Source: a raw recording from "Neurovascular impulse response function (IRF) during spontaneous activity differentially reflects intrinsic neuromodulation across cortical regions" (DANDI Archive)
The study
The authors use widefield imaging of dorsal cortex in awake, head-fixed mice to ask how spontaneous neuronal activity, haemoglobin changes and release of norepinephrine or acetylcholine relate, with pupil, whisking and body movement tracking arousal.

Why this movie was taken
It is one of many resting-state recordings, not chosen for its content; no stimulus is given. Female Thy1-jRGECO1a mouse with a GRAB-ACh sensor and windows over both hemispheres, anterior up (may be rotated or mirrored). Left: population neuronal calcium (jRGECO1a). Middle: acetylcholine (GRAB-ACh). Right: total haemoglobin (blood volume, from reflectance). Brighter is more, darker less, relative to each pixel's clip median; slow offsets are therefore hidden. Outside the exposed cortex is black. Single cells are not resolved. The excerpt runs 0-54 s, 181 frames 0.3 s apart; the middle and right panels are sampled every 0.6 s with interpolated frames between. Fluorescence is haemoglobin-corrected, but vessel artefacts can remain; motion and bleaching are uncorrected. No spatial scale. Pupil diameter peaks at 8-10 s (46% of eye diameter; recording median 24) and is about 18-21% from 30 s. Body movement is largest at 6-8 s, with smaller bouts throughout, for example at 26-28, 36-38 and 44-48 s.

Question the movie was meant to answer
How do calcium, acetylcholine and blood volume vary across cortex and time at rest, and does their relationship depend on arousal state?

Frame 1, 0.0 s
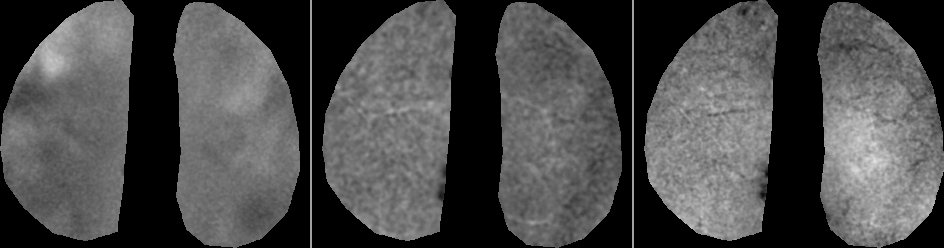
Three coupled systems are being read from the dorsal cortex of an awake mouse. Thy1-driven jRGECO1a reports calcium, and so pooled spiking and dendritic activity, mainly in excitatory pyramidal neurons. GRAB-ACh reports extracellular acetylcholine, which reaches the cortex chiefly through basal forebrain axons. Total haemoglobin reports blood volume, set largely by arteriole dilation. In other work, local activity dilates vessels within a second or two, while arousal and movement raise acetylcholine broadly and can shift vascular tone through other routes, including norepinephrine. The recording asks how closely the three follow one another, and whether arousal changes that link.

At the start, neuronal activity is local rather than global: calcium is high in a compact anterolateral patch of one hemisphere, probably frontal or sensorimotor cortex, with lower activity just behind it. The opposite hemisphere has only a fainter, broader lateral rise and a low posterolateral area. Acetylcholine sits near its median and is fairly even, slightly lower laterally in that second hemisphere; the fine lines are probably residual vessel signal. Blood volume is raised in the mid-to-posterior part of the second hemisphere and low anteriorly, so it does not match the current calcium focus. It may reflect earlier activity, but one frame cannot show that.

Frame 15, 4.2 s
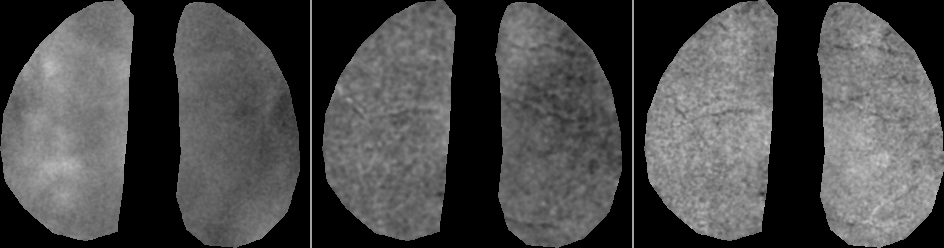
Cortical neurons keep regrouping into short-lived active networks, most lasting under a second. The opening anterolateral calcium focus is gone by 0.6 s, with activity just behind it instead. Medial mid-cortex then fires in both hemispheres at 1.2 s, frontal and anterolateral cortex on both sides at 1.8-2.4 s, and medial cortex again at 3.3-3.6 s. These roughly mirror-symmetric patterns probably reflect callosal links and shared thalamic input. By 4.2 s that symmetry has broken: the first hemisphere is active, with foci at the original anterolateral site and further back, while the other is low.

Acetylcholine rises with the two medial bursts, chiefly in the anteromedial part of the second hemisphere at 1.2 and 3.6 s, and is low between them at 3.0 s. This may be regional cholinergic release recruited together with the medial network, though motion or residual haemodynamics could contribute.

The posterior blood-volume focus in that hemisphere dims at 0.6-1.2 s, returns at 1.8-2.4 s and is nearly flat by 4.2 s. The whole-field dips at 0.6-1.2 and 3.0-3.6 s involve every area at once, so a motion or pressure change is likelier than local vessel control.

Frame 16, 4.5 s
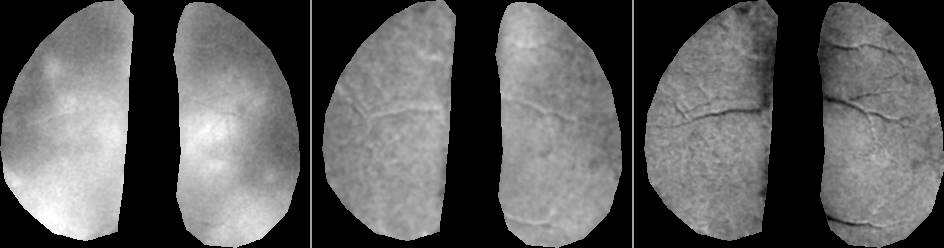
Neurons across much of medial and posterior cortex become active together in both hemispheres, between one frame and the next. The second hemisphere, low at 4.2 s, now has calcium foci in medial mid-cortex, probably trunk or hindlimb somatosensory areas, and a rise at its posterior end. In the first hemisphere, activity spreads over the posterior half, probably visual and retrosplenial cortex, while frontal and lateral cortex stay lower on both sides. Such a fast, bilateral recruitment suggests shared thalamic or callosal drive, and it fits the body movement of 4-6 s, which is already more than twice the recording median.

Acetylcholine also appears to rise broadly, consistent with movement-linked cholinergic release, but the value shown is interpolated between samples at 4.2 and 4.8 s, so its order relative to calcium is unknown.

Blood volume does not follow the calcium surge. The large veins running to the midline darken, as draining veins do at locomotion onset in other mice (PMC11931294), while paired bright and dark edges along finer branches suggest brain motion. Neither needs arteriole constriction, and motion may also contribute to the acetylcholine rise.

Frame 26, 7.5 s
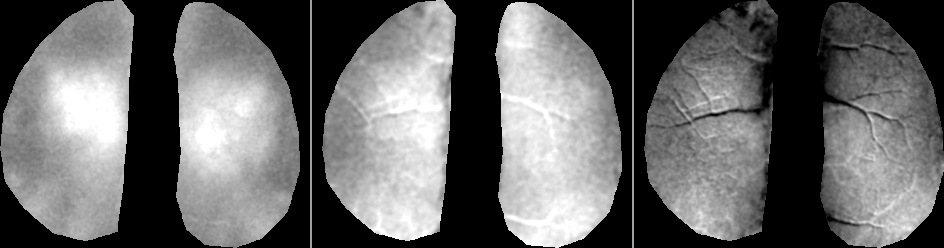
Acetylcholine jumps across nearly the whole cortex by 4.8 s and stays high, while neuronal calcium remains raised throughout and pulses on top of that. Calcium peaks at 4.8 s, eases at 5.1-5.7 s, when small lateral foci show in the second hemisphere, and surges again over most of both hemispheres at 6.3 s. Acetylcholine climbs only slightly further by 6.0 s, and vessel edges are no stronger at 5.4 s, which favours broad basal forebrain release over motion alone. Movement is already raised at 4-6 s, so release accompanies movement rather than preceding it; cholinergic axons across dorsal cortex follow movement in other mice (PMC10238096).

From 6.6 to 7.5 s neurons in medial mid-cortex of both hemispheres fire most strongly, easing briefly at 6.9 s. This is probably limb and trunk sensorimotor cortex carrying motor commands and sensory feedback. Posterior cortex, strongly active until 6.3 s, declines to less than half the medial level by 7.5 s but stays above its median.

Posterior blood volume rises by 5.4-6.6 s, mainly in the second hemisphere, plausibly delayed dilation after the 4.5 s activity, then partly subsides. Medial darkening in the draining veins, with sharp edges on finer branches, still suggests venous emptying and motion.

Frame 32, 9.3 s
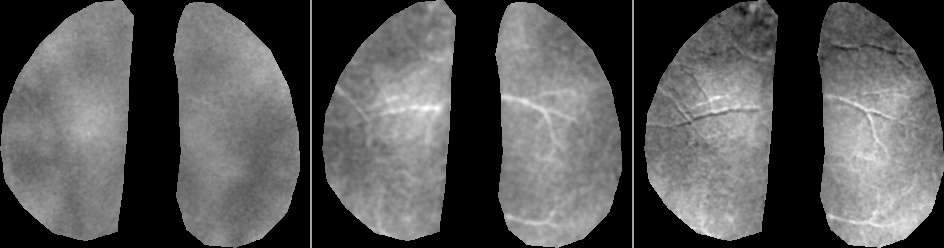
The movement-linked burst peaks and ends, and calcium and acetylcholine subside together, acetylcholine slightly behind. At 7.8 s calcium averaged over both hemispheres is the highest so far: medial mid-cortex is near its maximum and posterolateral cortex, probably visual areas, surges with it on both sides. Calcium falls to about two thirds of that by 8.4 s and half by 9.0 s, and by 9.3 s lateral and posterior cortex of the second hemisphere is back near its median. This probably reflects the end of the movement-related drive, perhaps with recurrent inhibition.

Acetylcholine keeps about 90% of its 7.8 s level at 8.4 s and 60% at 9.0 s, so it outlasts firing only briefly, and mid-cortex stays relatively raised. It falls while the pupil is still near its peak, so dilation here does not simply mirror acetylcholine; slower noradrenergic or iris dynamics may sustain it.

Blood volume now rises in mid and posterior cortex, most in the second hemisphere, as expected if arterioles dilate one to two seconds after firing. Frontal cortex stays low. Medial darkening recedes as vessel edges turn bright, so resettling of the brain or refilling of draining veins probably contributes.

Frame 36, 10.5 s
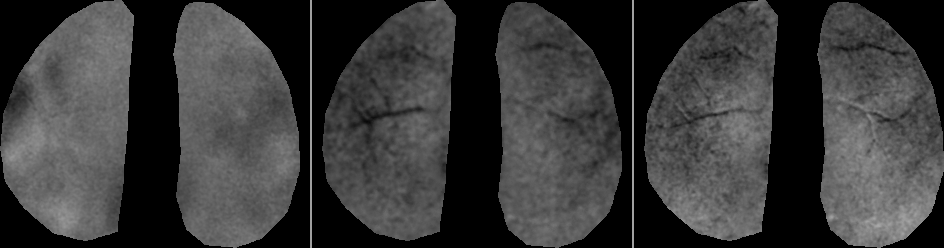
Acetylcholine falls quickly across both hemispheres as the arousal episode winds down, most steeply in the medial mid-cortex of the first hemisphere. It passes from raised at 9.3 s to generally low by 10.5 s, probably because basal forebrain axons release less while acetylcholinesterase clears what remains. Vessel lines in this map flip from bright to dark, so motion or residual haemodynamics contribute, but tissue between vessels dims too. The mid-cortical acetylcholine patch noted at 9.3 s overlapped a blood-volume patch that fades with it, so it may have been partly vascular.

Neurons return to local, asymmetric activity. Anterolateral cortex of the first hemisphere falls well below its median at 9.9-10.2 s, while the second gains medial and lateral foci behind mid-cortex at 10.2 s that mostly fade by 10.5 s. A lateral focus then appears behind the first hemisphere's low patch.

Blood volume drops in frontal and lateral cortex but stays higher posteriorly, especially in the second hemisphere. Most of this fall comes within 0.6 s, by 10.2 s, faster than arterioles would be expected to relax, so a pressure change or motion probably adds to any return of vessel tone.

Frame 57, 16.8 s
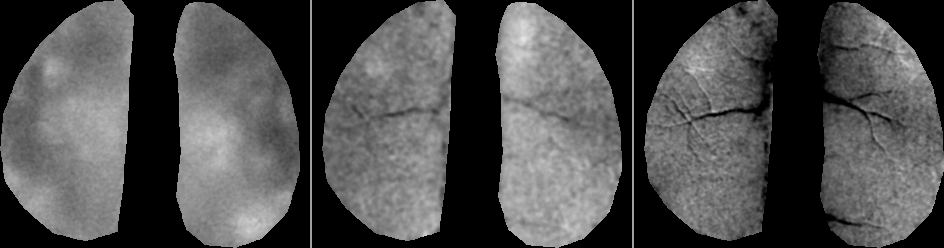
Cortical neurons now alternate between two broad network patterns, and acetylcholine tends to follow one of them. At 11.1-11.4, 14.4 and 16.8 s calcium is high in medial mid-cortex and at the posterolateral ends of both hemispheres, and acetylcholine rises at the same samples, above all anteromedially in the second hemisphere. At 13.8 s, and more weakly at 15.6 s, activity shifts to anterolateral frontal cortex on both sides with separate lateral foci, perhaps orofacial or whisker networks, while acetylcholine is below its median. Body movement is near its median at 12-14 s and raised at 14-18 s, so small movements may recruit the medial pattern together with basal forebrain release.

The link is not exact: acetylcholine bottoms at 10.8 s, but stays high at 12.0 s, when only weak frontal and anterolateral firing remains.

Blood volume alternates too, high across both hemispheres at 12.0 and, more weakly, 15.0 s and low at 12.6-14.4 and 16.2-16.8 s, partly in step with acetylcholine. With the low patch around a lateral vessel in the second hemisphere, this suggests some haemodynamic residue. At 16.8 s the darkening lies mainly in medial draining veins; venous emptying and motion may inflate that acetylcholine rise.

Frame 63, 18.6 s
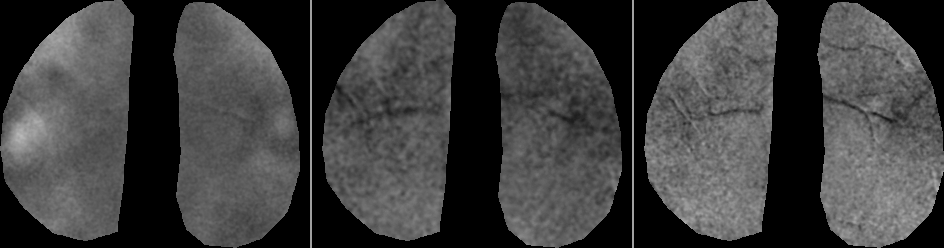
Neuronal activity moves from the shared medial-posterior network to lateral cortex, where populations switch between firing and quiet within about 0.3 s. The bilateral burst fades by 17.1 s, and the lateral and anterolateral cortex of the first hemisphere drops well below its median at 17.4 s. A lateral focus flares there at 17.7 s, is silenced at 18.0 s, then returns further back by 18.3 s and intensifies by 18.6 s. The second hemisphere joins laterally, most strongly at 18.3 s, but soon fades. This is probably whisker or other lateral sensory cortex alternating between synchronous excitation and inhibition or reduced input.

Acetylcholine loses its anteromedial peak by 17.4 s, then falls broadly between 18.0 and 18.6 s. It is still above its median during the 17.7 s flare and below it only by 18.6 s, so lateral firing here does not depend on low acetylcholine; the fall more simply follows the end of the medial burst.

Blood volume's rapid rebound at 17.4 s probably reflects draining veins refilling or the brain resettling. A later low around the second hemisphere's lateral vessel overlaps low acetylcholine, again suggesting haemodynamic residue.

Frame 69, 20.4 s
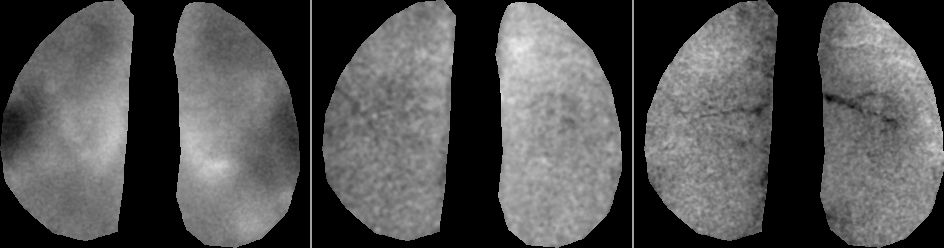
Cortical neurons complete another swing from the lateral network to the medial one, and acetylcholine swings with it. Calcium rises anterolaterally in both hemispheres at 18.9 s, more strongly in the first, then flares in lateral cortex of the second at 19.2 s. By 19.8-20.1 s the first hemisphere has an active lateral focus just behind a strongly low one, perhaps neighbouring whisker or other sensory territories with opposed drive. By 20.4 s medial mid-cortex is active on both sides and lateral cortex is low, a switch within about 0.3 s.

Acetylcholine stays low through this lateral activity. At 19.8 s the tissue remains dark although vessel lines have faded, so the trough is not just vessel residue. It rebounds by 20.4 s, most anteromedially in the second hemisphere, probably through renewed basal forebrain release; 0.6 s sampling cannot say whether it leads calcium.

Blood volume rises modestly in anterolateral cortex on both sides by 20.4 s, more in the second hemisphere, one to two seconds after firing began there, plausibly early dilation. Medial vein darkening at 20.4 s suggests venous emptying or motion, which may inflate the acetylcholine rise.

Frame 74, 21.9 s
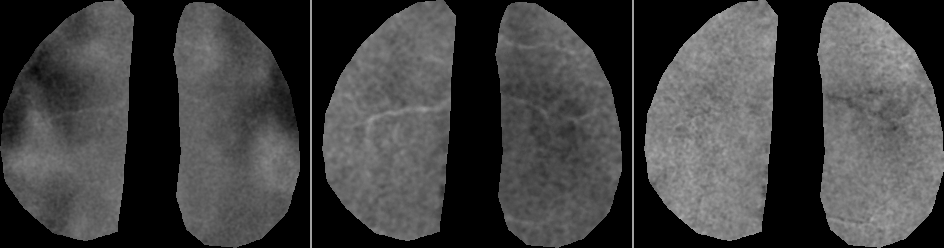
The medial network fires briefly, hands over to posterior cortex and collapses, after which lateral cortex takes over and acetylcholine drains away. By 20.7 s neurons at the posterolateral ends of both hemispheres, probably visual areas, are as active as medial mid-cortex or more. Calcium is down across both hemispheres by 21.0 s. A lateral focus in the first hemisphere then flares at 21.3-21.6 s and weakens as it spreads backward. The second gains a lateral focus by 21.9 s, while anterolateral cortex goes low on both sides, probably through withdrawn drive or inhibition.

Acetylcholine falls first in the second hemisphere, halving by 21.0 s and reaching its median by 21.6 s, while the first hemisphere holds its raised level through 21.6 s. The second hemisphere swings further, perhaps from uneven release or sensor expression. Tissue there dims between bright vessel lines, so vessel residue alone cannot explain it.

Blood volume rises across both hemispheres at 21.0 s, most in anterolateral cortex, about two seconds after firing began there at 18.9 s. This fits delayed dilation on top of a whole-field rebound that probably reflects venous refilling or resettling; it has mostly subsided by 21.6 s.

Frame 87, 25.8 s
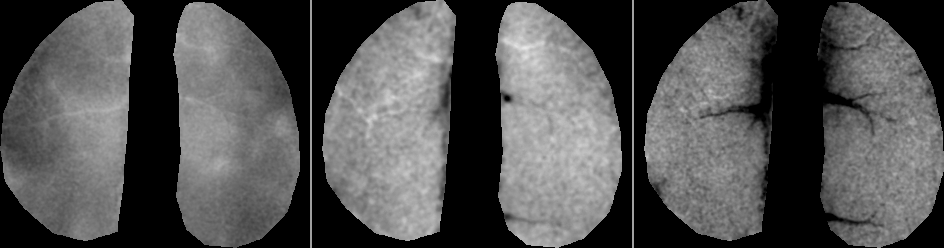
Lateral sensory networks build through a widespread lull into a near-global burst, and acetylcholine climbs from a deep trough to its highest level since the first arousal episode. Neurons stay active laterally or anterolaterally at 22.2-23.1 s while posterolateral cortex falls low, most in the first hemisphere, and at 23.4 s lateral and posterior cortex is low on both sides. By 24.0-24.3 s lateral cortex fires strongly on both sides, and at 24.6-24.9 s activity covers most of both hemispheres before shrinking to medial mid-cortex at 25.2 s. Medial cortex is rising again by 25.8 s.

Acetylcholine is lowest at 22.8 s and back near its median at 24.0 s, when lateral activity peaks. Most of its climb comes between 25.2 and 25.8 s, as medial calcium returns. Body movement is near its median at 22-24 s and about double that at 24-26 s, so this looks like movement-linked basal forebrain release.

Blood volume rises anterolaterally at 24.0 s on both sides, plausibly delayed dilation after earlier firing there, though the matching acetylcholine pattern suggests haemodynamic residue. Medial veins darken at 24.6 and 25.8 s, probably through venous emptying or motion, but acetylcholine also rises far from vessels.

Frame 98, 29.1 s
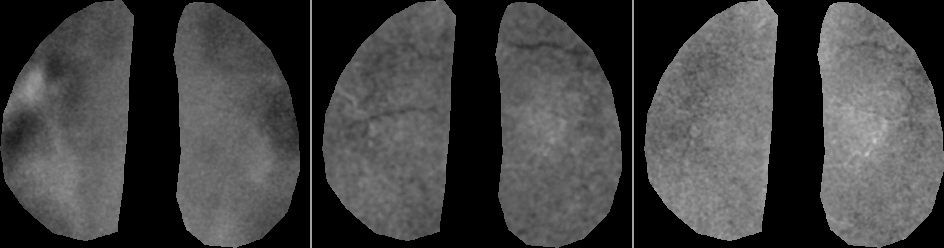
During the movement bout, medial mid-cortex fires in two bilateral bursts, each with its own rise in acetylcholine. Calcium peaks there at 26.1 s, stays high at 26.4 s, collapses by 27.0 s, and peaks again at 27.6-27.9 s with posterolateral cortex of the first hemisphere joining. This is probably repeated limb and trunk sensorimotor drive. Acetylcholine is high at 26.4 s, especially anteromedially in the second hemisphere, dips at 27.0 s, recovers by 27.6 s and is near its median by 29.1 s. At 26.4 s it stays high although vessel darkening has nearly cleared, strengthening the case for real release over motion.

Afterward, activity becomes local: posterior foci in the first hemisphere at 28.5 s, then by 29.1 s an active lateral site beside a strongly low one.

Blood volume builds in mid-cortex of the second hemisphere at 28.2-28.8 s, where a vessel branch brightens, about two seconds after the first burst and within a second of the second. This fits arteriole dilation, though the first hemisphere responds less. The matching acetylcholine patch there is probably partly haemodynamic residue.

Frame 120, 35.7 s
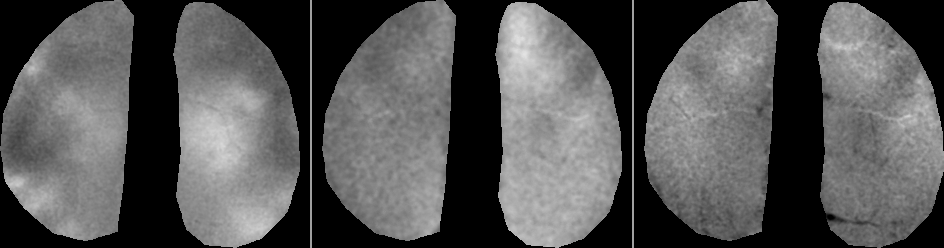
With the pupil now small, the cortex alternates between low-acetylcholine lulls with strong lateral bursts and medial bursts that bring acetylcholine back. At 29.7 s frontal and posterior cortex fall deeply low on both sides around active lateral foci. Medial mid-cortex then fires on both sides at 30.3 s, and acetylcholine rises from a trough at 30.0 s to a brief peak at 30.6 s, mainly medially in the second hemisphere. Medial veins barely change then, so motion is an unlikely cause.

Calcium next rises laterally in the second hemisphere at 31.2-31.8 s and very strongly in lateral cortex of the first at 32.4 s, probably whisker or other sensory areas, as acetylcholine reaches another trough; movement is near its minimum at 32-34 s. At 33.6 s anterolateral and lateral edges are strongly low, and by 33.9 s both sides burst there again.

Blood volume rises by 33.6 s in lateral and frontal cortex on both sides and persists to 34.8 s, consistent with delayed dilation, although bright vessel lines suggest some motion or venous filling.

By 35.4-35.7 s medial and posterior neurons are active again and acetylcholine climbs broadly, most anteromedially in the second hemisphere, with movement already raised at 34-36 s. Medial vein darkening implies motion or venous emptying contributes.

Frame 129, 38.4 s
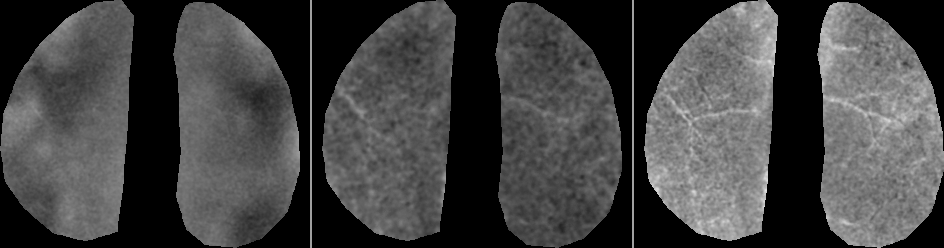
During the 36-38 s movement bout, cortical neurons fire in two waves, each passing from medial mid-cortex to the posterolateral ends. The first recruits probable visual cortex most strongly by 36.0 s and subsides by 36.6 s. The second peaks medially at 36.9 s, adds anterolateral foci on both sides at 37.2 s, perhaps forelimb or whisker areas, and reaches the posterior ends by 37.5 s, although the second hemisphere's end was only near its median just before. By 38.4 s activity has ended, with patches of anterolateral and lateral cortex moderately low on both sides, probably through withdrawn drive or inhibition.

Acetylcholine dips at 36.6 s, recovers at 37.2 s, then falls broadly to slightly below its median by 38.4 s, so release probably pulses with movement and medial firing even with a small pupil.

Blood volume swings oppositely, low at 37.2 s and high at 36.6 and 38.4 s. Such quick reversals, with vessel lines flipping, suggest brain motion or emptying and refilling of draining veins, which may exaggerate the acetylcholine swings; delayed dilation may contribute to the last rise.

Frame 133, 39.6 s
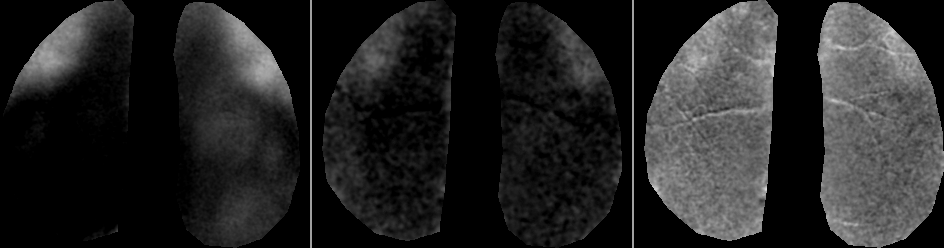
Anterolateral networks fire together while much of the remaining cortex falls silent, alongside a deepening acetylcholine trough. Neurons in anterolateral cortex of both hemispheres, low or patchy at 38.4 s, light up by 38.7 s and stay active through 39.6 s, probably orofacial, forelimb or whisker territory. Brief lateral foci follow in the first hemisphere at 39.0 s and the second at 39.3 s. By 39.6 s calcium collapses elsewhere, most completely in the first hemisphere. With the pupil small, this resembles a cortical down state, with synaptic drive withdrawn, though such a fast drop could include an optical component.

Acetylcholine falls in steps, consistent with reduced basal forebrain release, but patches over the firing sites stay relatively raised. These appear by 39.0 s, before blood volume clearly rises there at 39.3-39.6 s, so haemodynamic residue alone is a weaker explanation; local release or optical crosstalk is possible. That vascular rise fits early dilation after firing. Dark vessel lines in the acetylcholine map still show imperfect correction or motion.

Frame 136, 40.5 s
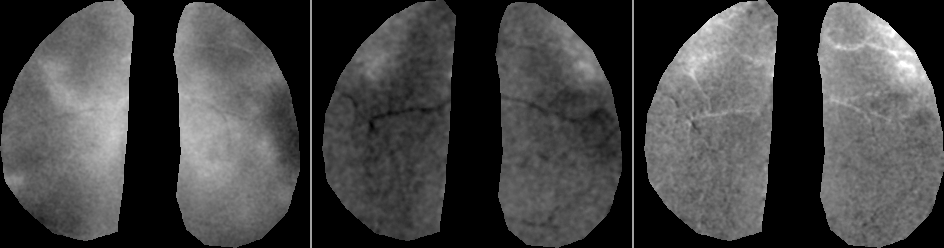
Neurons leave the widespread silence within 0.3 s, and activity then passes from lateral to medial cortex. By 39.9 s calcium is back near its median over most of both hemispheres, with posterolateral cortex still low. Such a quick return fits a brief down state ending, though an optical dip remains possible. At 40.2 s lateral and anterolateral populations fire beside a low band just medial to them, perhaps through surround inhibition. By 40.5 s medial mid-cortex is active on both sides and the lateral edge of the second hemisphere is low.

Acetylcholine stays in its trough through 40.2 s, then begins a broad recovery as the medial network returns. Its order relative to calcium is uncertain because the 40.5 s value is probably interpolated.

Anterolateral blood volume builds steadily on both sides, one to two seconds after firing began there, good evidence for activity-driven dilation. The acetylcholine patches persist with it after calcium there subsides, so haemodynamic residue now seems likelier than I judged at 39.6 s, and crosstalk less likely.

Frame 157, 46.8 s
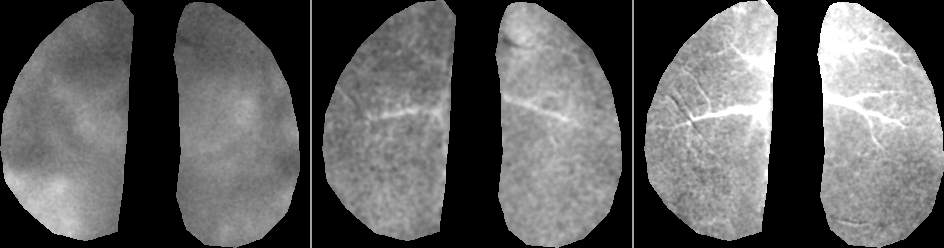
Neuronal activity shifts from lateral and frontal networks to bilateral medial-posterior bursts, and acetylcholine rises as the 44-48 s movement bout begins. At 41.4 and 42.6 s lateral cortex fires only in the second hemisphere, but at 42.0 s lateral and anterolateral cortex bursts strongly on both sides. At 43.8-44.1 s calcium is high across anterior cortex, strongest in the first hemisphere, with posterolateral cortex strongly low there, probably through withdrawn drive or inhibition; lateral edges follow on both sides by 44.7 s. Medial mid-cortex then fires on both sides at 45.0-45.3 s with the posterolateral ends joining, everything dips at 46.2 s, and by 46.8 s the first hemisphere's posterolateral cortex, probably visual, dominates.

Acetylcholine is low through 44.4 s, rises at 45.0 s with the medial burst, mainly anteromedially in the second hemisphere, dips at 46.2 s and rises broadly by 46.8 s, consistent with movement-linked release.

Anterolateral blood volume subsides by 42.6 s and rises again at 43.8-44.4 s, about two seconds after the 42.0 s burst, plausibly delayed dilation. Medial veins then flip from dark at 45.0 s to very bright at 46.8 s. Swings this fast and this confined to large veins and nearby tissue suggest venous emptying and refilling or brain motion.

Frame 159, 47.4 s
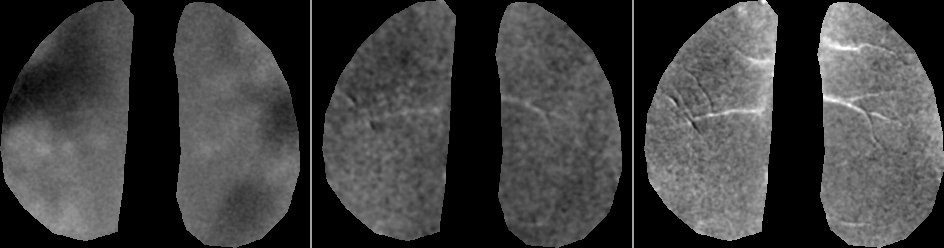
The movement-linked activity breaks up, and acetylcholine falls while the mouse is still within its movement bout. The probable visual cortex burst in the first hemisphere fades by 47.1 s as neurons fire briefly at two small lateral sites in the second and a faint anterolateral strip in the first. By 47.4 s anterolateral cortex of the first hemisphere is strongly low, as are lateral and posterolateral patches of the second. These lows follow local firing only loosely, so withdrawn thalamic or cortical drive is as likely as recurrent inhibition.

Acetylcholine drops across both hemispheres within 0.6 s. It falls as much posteriorly, where blood volume changes far less than in medial cortex, so reduced basal forebrain release with rapid clearance probably contributes.

Anteromedial blood volume collapses equally fast, while vessels stay bright but thinner. Dilation rarely reverses so quickly, so the preceding rise was probably largely a venous or motion effect.

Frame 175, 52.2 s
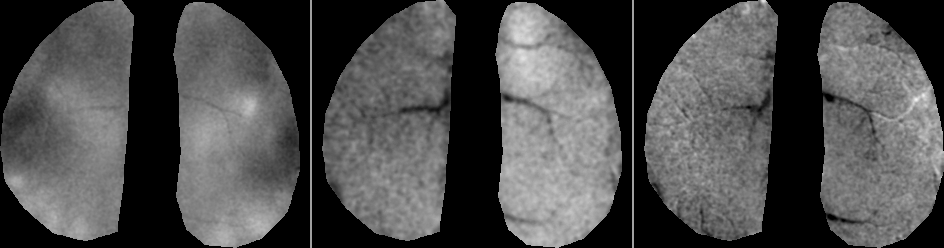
After the main movement bout, widespread lulls and a single strong medial burst alternate with lateral activity that trades between hemispheres. Calcium is low across much of both hemispheres at 48.3-48.6 s. At 48.9 s lateral neurons in the second hemisphere are active and those in the first strongly low, and at 49.2 s medial mid-cortex fires strongly on both sides; movement at 48-50 s is still about twice its median. By 50.7 s the first hemisphere's lateral cortex leads, and at 51.3 s it is low again beside a narrow lateral focus in the second, perhaps whisker cortex, probably reflecting separate sensory drive.

Acetylcholine is deepest at 48.6 s. With the medial burst it recovers at once in the posterior second hemisphere, and the first follows by 49.8 s. At 52.2 s it rises again with a modest medial-posterior burst, but almost only in the second hemisphere, so the medial link persists with a small pupil.

Anterior and medial blood volume surges at 49.8 s, just 0.6 s after the medial veins were dark, and has partly subsided by 50.4-50.7 s. Such a rebound is likelier to be venous refilling or brain motion than dilation. Acetylcholine barely follows it, so blood volume alone does not set that signal.

